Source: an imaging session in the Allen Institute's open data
# Strong gratings quieten most inhibitory cells in a running mouse's upper visual cortex

One might expect a stronger image to recruit more inhibitory neurons. In this patch of primary visual cortex, most of them did the opposite. Of 560 inhibitory cells in the top 300 µm, 82% became less active as the contrast of a slowly drifting grating rose, and only 10% became more active. The population was busiest when the screen was plain grey or the grating very faint.

The two groups were not simple mirror images. Running quadrupled the minority's visual response but left the majority's suppression about the same. Fast gratings drove the minority only a third as strongly as slow ones, yet suppressed the majority in full. And within the majority were 33 cells that rose instead for the fastest grating, about half of them only after a delay of more than a second.

## The circuit and the experiment

Cortical inhibition comes from several families of interneurons. Parvalbumin (PV) cells inhibit the cell bodies of excitatory neurons. Somatostatin (SST) cells inhibit their dendrites and also inhibit other interneurons. VIP cells mainly inhibit SST cells. Layer 1, just under the brain surface, holds neurogliaform and related cells that act on the dendritic tips where feedback from other areas arrives.

In this five-month-old female mouse, the calcium indicator jGCaMP8s was targeted to all inhibitory neurons, so the families were recorded together but could not be told apart. Every family name attached to a group below is a guess. Eight planes, each 400 µm square, were imaged about 9.5 times a second at depths from 32 to 296 µm, spanning layer 1 and layers 2/3. Activity is given as ΔF/F, the percentage by which a cell's fluorescence exceeds its baseline, and differences are given in percentage points.

The mouse had no task. For 62 minutes it watched 1,091 gratings, each drifting for two seconds in one of eight directions and followed by one second of grey. Two blocks varied contrast from 5% to 80% at a drift rate of 1 Hz. Two others held contrast at 80% and varied the rate from 1 to 15 Hz. Occasional trials were blank, and six minutes of grey divided the session. The logged stimulus times ran 20 seconds early and were shifted to match. The stimulus values attached to each trial were inferred from the order of conditions, in a way the responses support.

The mouse was a vigorous stop-and-go runner. It ran 67% of the time, in bouts typically lasting 4.4 seconds, with pauses of two to three seconds. It never rested for more than about 16 seconds. These results therefore describe an active animal, and "still" means a short halt. No pupil or eye record was available.

## Grey screen is an active state

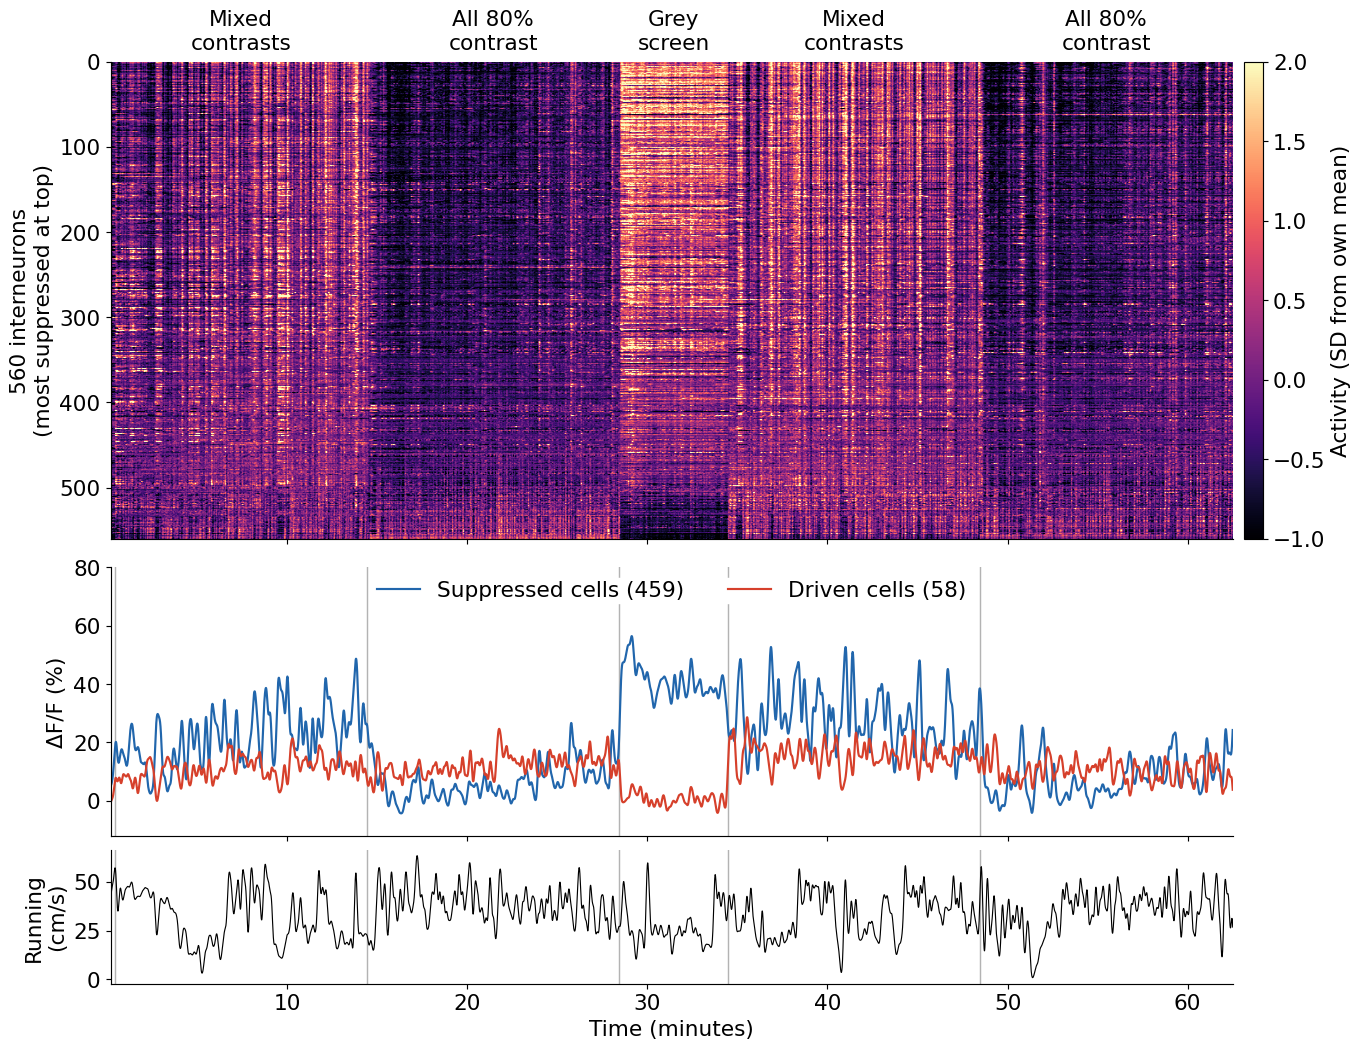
The figure shows the whole hour. The bright band in the middle is the grey screen, and the two dark bands are the blocks of high-contrast gratings. The slow climb over the first ten minutes comes from the estimate of baseline and is absent from the raw fluorescence.

Call the 459 cells whose response fell with contrast *suppressed cells*, and the 58 whose response rose *driven cells*. Suppressed cells averaged 41% ΔF/F on grey, against 6% and 8% in the two high-contrast blocks. Driven cells went the other way, from about zero on grey to 10–12%.

Activity on grey was dense and sustained. Judged over half-second stretches, the typical suppressed cell stood clearly above its noise level 75% of the time, compared with 15% of the time in the high-contrast blocks. At an average moment, 54% of all interneurons were active on grey and 21% during those blocks. Strong patterns thus turned a nearly continuous signal into a sparse one.

Running does not account for this. Suppressed cells were far more active when the mouse stood still before grey (37%) than when it ran before strong gratings (9%). Nor does a slow change in the recording: contrasts were interleaved, and 99% of the cells classed as suppressed in the first contrast block kept that sign in the second. Glow from the surrounding mesh of axons and dendrites also fell with contrast, but 431 cells remained suppressed when it was subtracted in full. Among the brightest quarter of cells, where such contamination matters least, 95% were suppressed.

The likely basis is a steady background drive in the alert animal, which visual input interrupts. Suppression emerged about 0.2 seconds after grating onset, roughly one imaging frame after the driven cells began to rise. That order would fit inhibition by the driven cells, but a falling calcium signal is always slower to show than a rising one.

## Suppression reaches well below layer 1

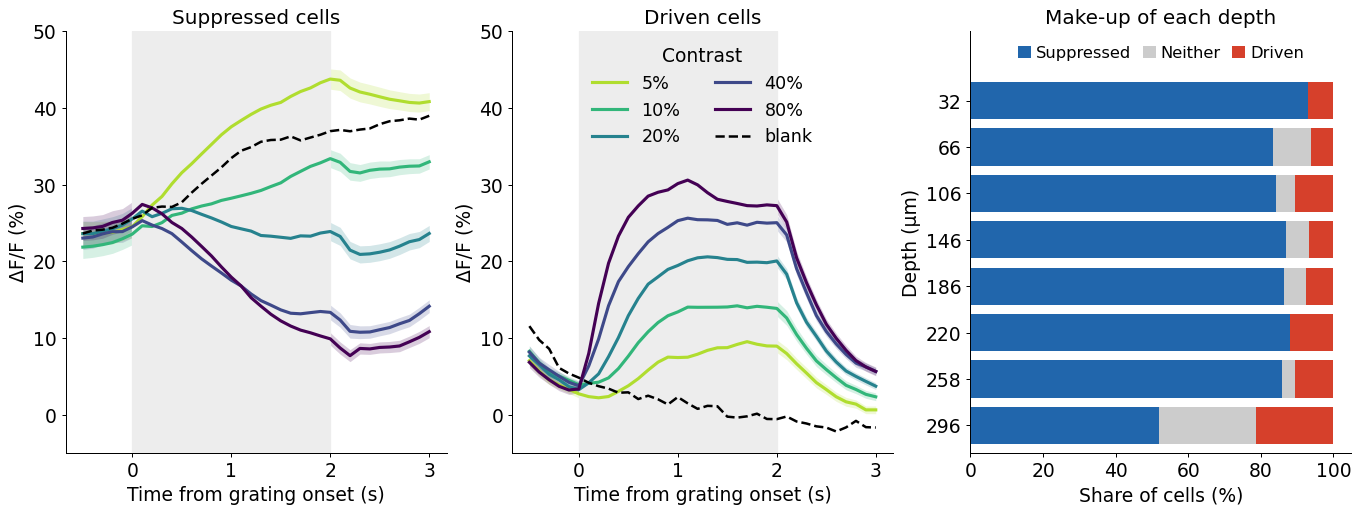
Both groups were graded by contrast. Late in the grating, suppressed cells stood at 42%, 31%, 23%, 14% and 12% ΔF/F for contrasts of 5%, 10%, 20%, 40% and 80%. Driven cells climbed from 9% to 28% over the same range. By the stricter test of comparison with blank trials, the strongest grating lowered activity in 384 cells and raised it in 80.

The mixture hardly changed over most of the depth. Suppressed cells made up 93% of the shallowest plane and 83–88% of every plane from 66 to 258 µm. Only at 296 µm did their share drop, to 52%. There, driven cells made up 21%, against 9% in the planes above.

Part of this is expected from other work. VIP cells prefer low contrast and are suppressed by high contrast, while SST cells prefer high contrast (Millman et al., 2020, eLife). Layer 1 neurogliaform cells also favour low contrast, whereas those in layers 2/3 favour high contrast during running (Huang et al., 2024, preprint). The suppressed group therefore probably includes VIP and layer 1 cells. The driven group may mix SST cells with PV and neurogliaform cells. A few of its members lay in layer 1, where SST cell bodies are scarce.

The size of the suppressed group is the surprise. Layers 2/3 contain many PV cells, and with brief gratings up to 60° wide, responsive PV and SST cells were almost always excited (Bugeon et al., 2022, Nature). Either such cells were under-represented among those visible here, or long, large gratings suppress many PV cells too. The second is plausible in theory. In models of strongly recurrent cortex, enlarging a stimulus reduces both the excitation and the inhibition that a neuron receives (Obeid and Miller, 2025, eNeuro).

## Much of the response to faint gratings is recovery

Suppressed cells rose by 15 points during a 5% grating, which looks like great sensitivity to faint patterns. But they also rose by about 10 points on blank trials, when nothing appeared. They were climbing back from earlier, stronger gratings. With starting level and running allowed for, the faint grating added only 4.7 ± 2.4 points to the group as a whole.

Some cells were truly excited: roughly 85 of the 459 exceeded their blank level. The excess was 7–10 points at depths of 146–220 µm, and within about 2 points of zero in the top three planes. Faint patterns thus seem to excite a subset in layers 2/3, as VIP cells would predict, while merely sparing the cells near the surface. This comparison rests on only 14 blank trials.

The carry-over between trials was large. Late in a grating, the previous grating's contrast still had half as much influence on a suppressed cell's fluorescence as the current one, whereas driven cells showed none. It is tempting to call this a memory of contrast. However, it shrank to 1–2% once a passive decay of about two seconds was allowed for, so slow clearance of calcium could explain it. That decay was estimated from the same signals, and driven cells faded in only half a second with the same indicator. Either suppressed cells clear calcium more slowly, or their firing itself changes slowly.

## Fast gratings suppress the majority even as the minority fades

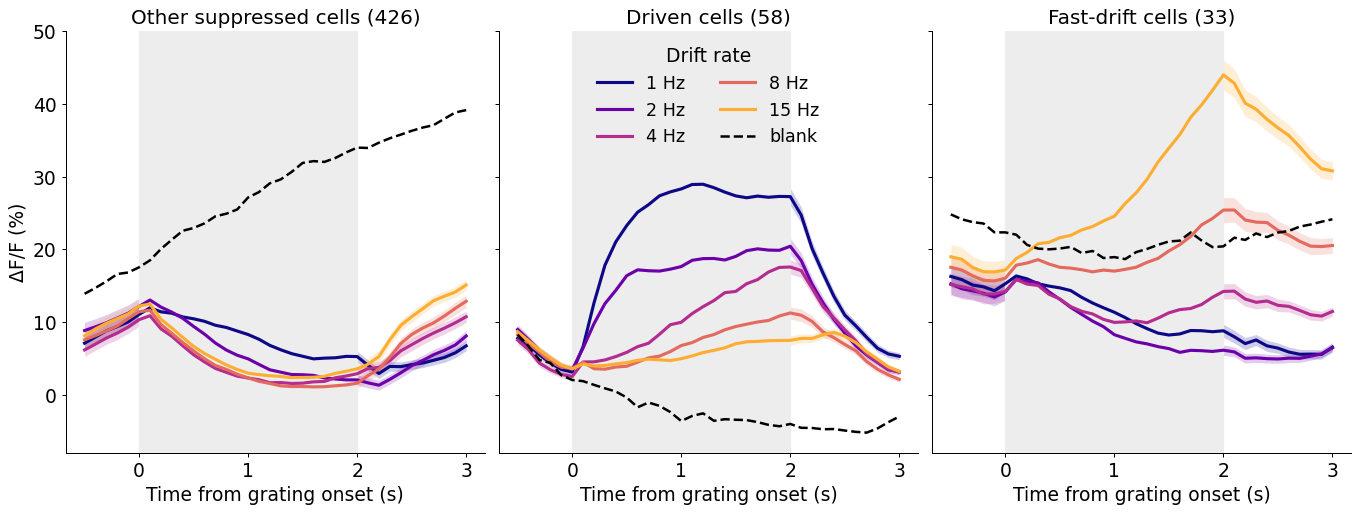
The simplest circuit would be a see-saw, in which contrast excites the driven cells and they inhibit everyone else. Such connections exist. SST cells inhibit VIP cells, and in auditory cortex they tightly control the sensory responses of layer 1 interneurons (Abs et al., 2018, Neuron). If that were the whole story, a stimulus that engages the driven cells only weakly should release the rest.

Drift rate provided the test. Of the 58 driven cells, 49 preferred the slowest rate. The group's activity above blank trials fell from 31 points at 1 Hz to 11 points at 15 Hz. Yet the main body of suppressed cells stayed down, at about 5% ΔF/F for 1 Hz and 3% for 15 Hz, compared with 32% on blank trials.

The comparison with faint gratings makes the point most clearly. A faint slow grating and a strong fast one left the driven cells at much the same level, 9% and 7%. During the first, the majority rose to full activity. During the second, it sank to near its floor.

The average activity of the driven cells therefore does not by itself set the suppression. Six driven cells did prefer 15 Hz, and they or deeper inhibitory cells could supply it. Alternatively, strong gratings may withdraw excitation from the upper layers. Calcium signals cannot distinguish added inhibition from lost excitation.

## A small group rises at 15 Hz

Thirty-three suppressed cells, 6% of all those recorded, broke the pattern (right panel above). Late in a strong 1 Hz grating they had fallen by 6 points. With the same grating at 15 Hz they had risen by 18 points, whereas on blank trials they fell by 3. About 20 of them ended above their level on prolonged grey and so were truly excited. The rest only climbed back towards it. The rise held up across the session: all 24 such cells picked out from the first drift-rate block rose at 15 Hz in the second.

Many responded late. Eighteen of the 33 fast-drift cells took 1.2–1.7 seconds to reach half their peak, and the group's signal was still climbing when the grating ended. A half-second stimulus would have missed most of this response. A slow build-up was not theirs alone. Driven cells reached half their peak about 0.4 seconds into a 1 Hz grating, but needed about a second at 4–15 Hz.

The fast-drift cells favoured the middle depths. They made up 9% of cells between 146 and 258 µm and 2.5% of those above, with none in the shallowest plane.

Their response was larger during running than during halts (25 against 7 points). The mouse tended to slow when a fast grating appeared and to speed up again a second later, just as these cells rose. That does not explain the rise, which was as large and as late when the mouse ran throughout without speeding up. One guess is that these cells receive synapses that strengthen during rapid, repeated input. Another is that fast motion evokes a delayed arousal signal to which they are especially sensitive. Weaker inhibition from the driven cells could also contribute.

## Running adds to one group and multiplies the other

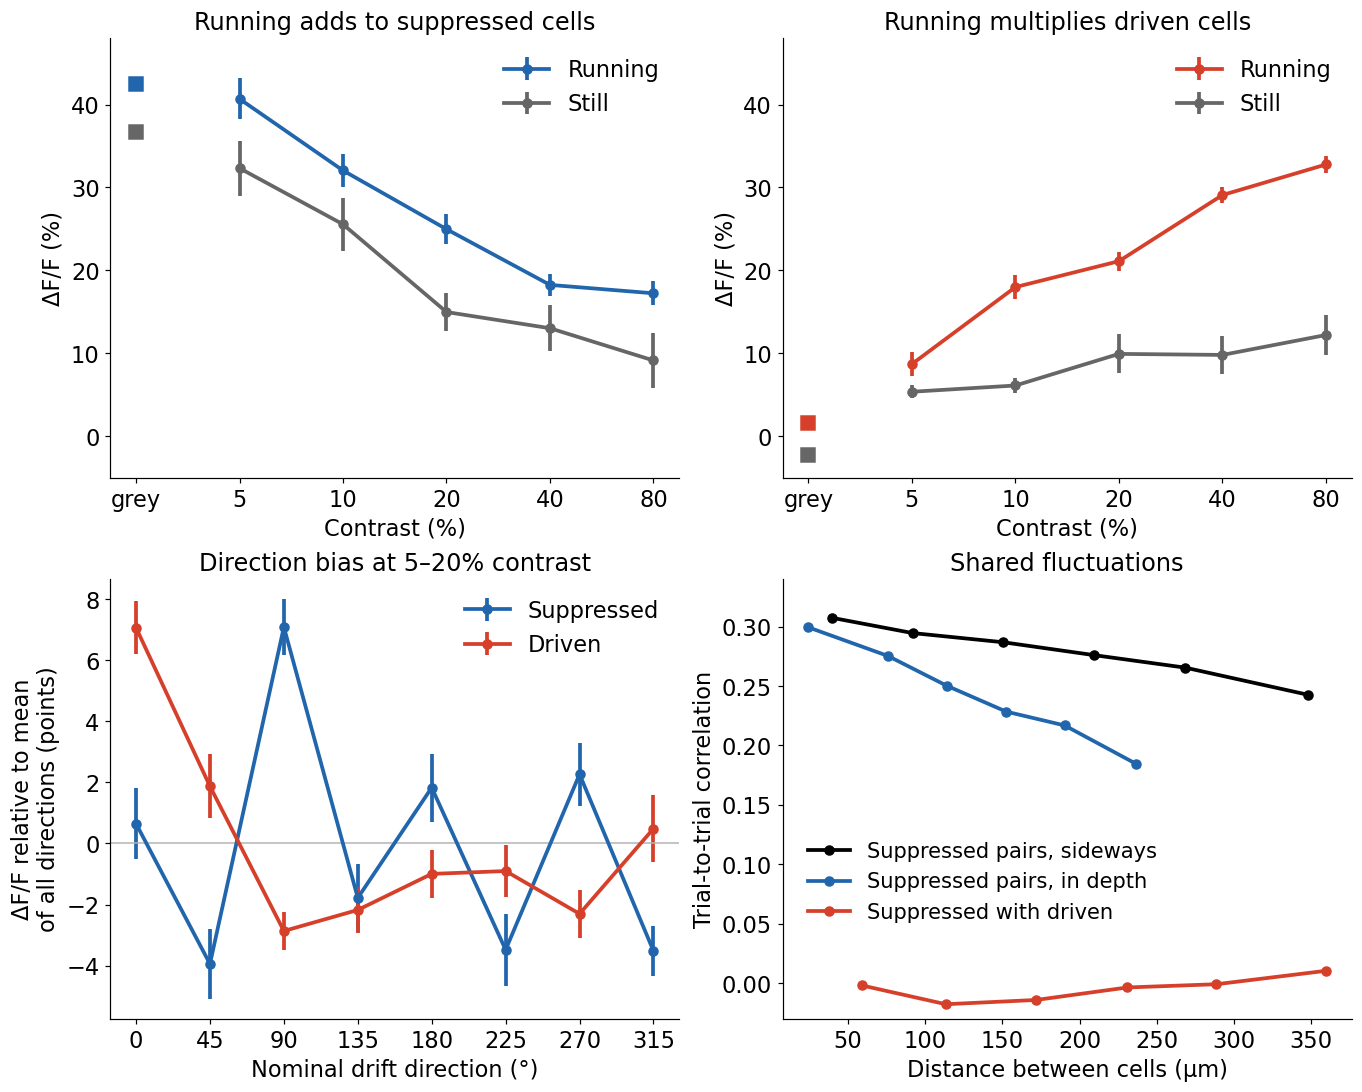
Running lifted suppressed cells by about 8 points, by a similar amount at every contrast, and by 5–6 points on grey (top left). That is roughly a quarter of the difference between grey and the high-contrast blocks. The lift was smallest near the surface, 4 points at 32 µm, and largest at 258 µm, where it reached 14.

In driven cells, running changed the size of the visual response itself (top right). A strong, slow grating raised them by 28 points during running and by 7 points during halts, measured over 99 and 26 trials. All 58 cells changed in this direction, and the effect appeared in both halves of the session. On grey, running added only 4 points. Movement of the brain under the microscope would be unlikely to produce an effect so dependent on the stimulus.

Because halts lasted only seconds, this gain must switch within seconds too. It probably follows locomotion, or a fast arousal signal tied to it. The result matches the finding that running increases SST responses to large stimuli (Dipoppa et al., 2018, Neuron). A steady added input, perhaps cholinergic, would explain the majority's lift. Driven cells may need visual and running-related input together to fire strongly.

This is a second difficulty for the see-saw. While the driven cells' response quadrupled, the fall in suppressed cells during the same gratings was 5.5 points in both states, although they were then close to their floor. Their fall across the whole range of contrasts was also alike, about 23 points whether the mouse ran or stood.

## Weak gratings reveal two direction biases

At contrasts of 5–20%, the two groups favoured directions at right angles to each other (bottom left). Suppressed cells were 7 points more active for the direction nominally at 90°, a vertical drift, than for the average direction. It was the best direction for 53% of them, whereas shuffled trials gave the most popular direction about 30%. The bias was strongest near the surface, with 57–83% of suppressed cells sharing it in the top three planes and 33–44% in the bottom four. All four horizontal and vertical directions left the group more active than any oblique one.

Driven cells as a group instead favoured the nominal front-to-back direction, also by 7 points, although it was the best direction for only about a third of them. Both biases recurred in each half of the session, and running speed did not differ reliably between directions. Even a 5% grating left a readable trace. Its direction could be identified from the population on 41% of held-out trials, against 46% at the highest contrast and 12.5% by chance.

Millman and colleagues found that VIP cells prefer faint front-to-back motion. Here that preference belonged to the other group. The disagreement is tentative, because the absolute angles are inferred and eye movements were not measured. The biases may be inherited from direction-selective input to this part of the visual map.

## Shared fluctuations spread further sideways than downward

With the effects of stimulus and running set aside, suppressed cells still rose and fell together from trial to trial (bottom right). Close neighbours had a correlation of 0.30. About 200–250 µm of sideways separation lowered it only to 0.27, whereas a similar separation in depth lowered it to 0.20. The difference survived fuller removal of background glow and allowance for noisier cells. Neighbours in different planes were about as correlated as neighbours overall, and there was no sign of single cells being counted twice.

Driven cells shared weaker fluctuations among themselves (0.13). Between a suppressed and a driven cell the correlation was essentially zero, or −0.06 with the background glow fully removed. That small shift matters when cells are pooled: the correlation between the two group averages went from about −0.1 to −0.5. The groups may therefore oppose each other from trial to trial, and mutual inhibition remains possible.

The suppressed cells thus behave like broad, overlapping sheets. Axons that run horizontally and end at particular depths, such as feedback or neuromodulatory fibres, could produce this pattern, and so could a change in the mix of cell types with depth. Unmeasured changes in arousal are a likely part of what the cells share.

## What this suggests

In this one active mouse, a strong pattern changed which inhibitory cells were at work. A large, continuously active population gave way to a small one that favoured slow drift and running, and fast drift brought in a third set. If the driven cells are largely SST cells, inhibition of excitatory cells' dendrites passes from layer 1 cells to SST cells as contrast rises. Excitatory cells were not recorded, and a few strongly firing interneurons could outweigh many quiet ones, so total inhibition need not have fallen. The open questions are what suppresses the majority during fast motion, and why responses to that motion take a second or more to build.

